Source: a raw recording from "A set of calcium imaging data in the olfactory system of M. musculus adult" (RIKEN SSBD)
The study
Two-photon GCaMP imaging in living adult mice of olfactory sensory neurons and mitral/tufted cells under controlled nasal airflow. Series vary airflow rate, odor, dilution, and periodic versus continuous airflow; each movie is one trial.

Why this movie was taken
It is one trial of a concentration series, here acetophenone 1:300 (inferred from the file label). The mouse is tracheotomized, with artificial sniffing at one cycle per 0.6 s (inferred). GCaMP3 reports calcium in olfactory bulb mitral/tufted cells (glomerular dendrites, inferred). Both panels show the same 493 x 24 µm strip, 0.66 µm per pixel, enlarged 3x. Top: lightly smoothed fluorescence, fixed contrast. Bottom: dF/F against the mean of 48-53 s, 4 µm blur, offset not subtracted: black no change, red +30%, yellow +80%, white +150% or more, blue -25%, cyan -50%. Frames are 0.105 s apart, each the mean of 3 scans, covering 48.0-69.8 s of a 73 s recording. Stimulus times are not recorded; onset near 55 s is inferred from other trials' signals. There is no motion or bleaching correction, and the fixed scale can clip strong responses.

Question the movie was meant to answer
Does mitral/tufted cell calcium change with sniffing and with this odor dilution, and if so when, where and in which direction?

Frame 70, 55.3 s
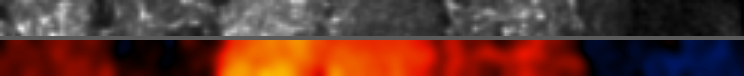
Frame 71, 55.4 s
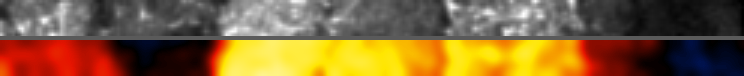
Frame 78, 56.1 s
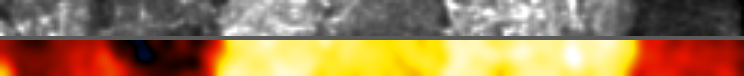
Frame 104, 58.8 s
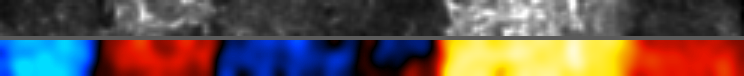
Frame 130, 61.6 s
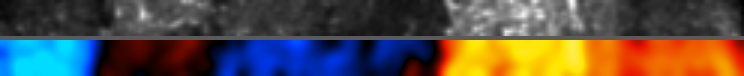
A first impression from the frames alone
Brief weak excitation, then loss of nearly half the baseline fluorescence and of the whole sniff rhythm for over 10 s. Seen: tufts rise to about 43% by 55.7 s, cross baseline near 56.5 s, reach about -45% by 58.8 s and stay there to the last frame. Their processes nearly vanish, the pattern is almost frozen, and the sniff ripple is gone although the pump still drives other glomeruli. Known: mitral/tufted suppression by odor is common, and airflow can maintain glomerular calcium. Inference: the -45% plateau may be a fluorescence floor, so much of the earlier 'rest' was sniff-driven calcium that odor switched off. A depth this steady, persisting about 8 s after excitation ends elsewhere, is unusual. Adapted sensory axons, lasting inhibition or a silenced cell population would all fit.

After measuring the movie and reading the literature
Odor silences a glomerulus's breathing rhythm for seconds
In one trial, an odor briefly excited 3 of 7 imaged mouse smell-processing areas and then erased nearly all of their breathing-linked calcium pulse and left them dimmer than at rest, one of them far dimmer, until the film ended about 8 s after the odor response faded elsewhere; the cause was not tested.

First, the limits. This is one trial, with no blank, no second movie, no sensory-input imaging, no pump-off period and no recovery. The fall in calcium signal is seen; its cause is untested.

Before odor, the end glomerulus (G1) swings by about 20% of its mean with each artificial sniff, in opposite phase to its neighbour. It is excited from about 55.3 s, peaks at 55.7 s, is below rest by 56.6 s and reaches a plateau by 58.6 s that lasts to 69.8 s. The reader's -45% is right for uncorrected dF/F; an approximate zero level gives about -56%, and the plausible range is -47 to -68%.

Its rhythm is almost entirely gone. About 1% of the pre-odor ripple remains, within noise, and adding back 1-2% is detected. Checked block by block, no part of G1 keeps more than 5%, so spatial averaging of opposite phases did not create the loss; averaging of 3 scans removes only 5% of a ripple. G2 and G7 keep all of theirs, so the pump runs. Shifts are at most 0.12 px and the neighbour is unchanged. The excerpt ends at 69.8 of 73 s, so the duration is a minimum.

G1 is not alone: G3 and G4 also burst early, collapse during odor and keep only 1-3% of their ripple (3 of 7 regions). G5 and G6 lose 70-77% after sustained excitation, and G2 and G7 lose none, so the effect is graded.

I favour loss of sensory drive by adaptation or block, at about 50%. Support: both odor and airflow responses vanish, G1 scarcely changes when odor responses end elsewhere, and published M/T suppression usually accompanies reduced glutamate (PMC8059884). Against it: neither early onset nor peak size predicts silence, since G6 and G7 peaked higher and G7 kept its ripple; G1's burst was only 1.6-fold. G1 also fell just as G2, G6 and G7 rose, which favours lateral inhibition. I put lasting inhibition at 27%; its weakness is no release for about 8 s.

The idea that the plateau is a calcium floor, and so that much of 'rest' was sniff-driven, remains open. Extrapolating resting declines gives floors from 57 to 0.5 units depending on the assumed decay time, against a plateau of 27.

Suppression, high-concentration adaptation and loss of inhalation coupling are known. What I did not find in print is near-total loss of air-driven rhythm lasting seconds after odor. The likely source, Iwata et al. 2017, could not be read and may plot this trial.

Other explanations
1. Lasting intra- or interglomerular inhibition of mitral/tufted cells, input intact. FOR: G1's fall coincides with the rise of G2, G6 and G7; suppression growing with excitation of other glomeruli is reported (PMC11908152). AGAINST: no release after neighbours return to baseline near 62 s, to 69.8 s; it must remove about 98% of the ripple; little glutamate-independent suppression was found in PMC8059884. 27%.
2. Presynaptic inhibition of axon terminals, or transmitter depletion. FOR: loses odor and airflow signals together. AGAINST: nothing direct; PMC4585128 argues against synaptic depression for habituation after 30 s odor. 11%.
3. Odor blocks receptors (inhibition, antagonism), with lingering odor. FOR: a listed cause of suppression. AGAINST: all 3 regions were excited first. 9%.
4. Optical or processing artefact. AGAINST: shifts at most 0.12 px, sharp border, ripple intact in G2 and G7, block-wise loss. No calcium-independent channel or blank. 3%.

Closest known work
NEAREST OPENED: PMC8059884, glutamate and calcium imaging of M/T glomeruli. Same: excitation then suppression (3.5% of glomerulus-odor pairs), more adaptation and less inhalation coupling at high concentration, matched pre- and postsynaptic suppression. Differs: suppression measured only to 0.5 s after odor; the passages read do not describe near-total loss of the air-driven rhythm lasting seconds after odor. What is left as new is that duration and completeness, in 3 regions of one trial.
PMC4585128 (opened): M/T GCaMP2 odor responses reduced for minutes after 30 s odor, attributed to peripheral adaptation; resting sniff rhythm not the measure.
PMC6666444, Lecoq 2009 (not in the open collection): by citation only, fast peripheral adaptation at high concentration.
PMC11908152 (opened): M/T suppression rising with concentration, attributed to inhibition.
PMC13116878 (opened): resting glomerular calcium partly maintained by airflow and sensory spiking.
PMC3578271 (opened): odor-inhibited juxtaglomerular cells.
PMC6597857 (opened): sparse M/T suppression under artificial inhalation.
PMC7378796 (opened): sniff-locking of sensory and output neurons.
PMC8369031 (opened): adaptation review.

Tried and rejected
Drift, defocus, repeats and saturation. Stopped pump (G2 and G7 keep their ripple). Insensitive measure (injection test). Opposite-phase cancellation by averaging, frequency shift, 3-scan smoothing. Uniqueness of G1: rejected, G3 and G4 match. 'Strong early burst predicts silence': tested and not supported. My earlier claim that resting decay extrapolates to the plateau: withdrawn, because the result runs from 57 to 0.5 units as tau goes from 0.18 to 0.66 s. Offset from photon statistics: approximate only, because of read noise and display smoothing. Small declines in G3 (40.7 to 37.0) and G4 (21.6 to 16.4) at odor end, and weak ripple there during odor, may be real or scatter from G5.

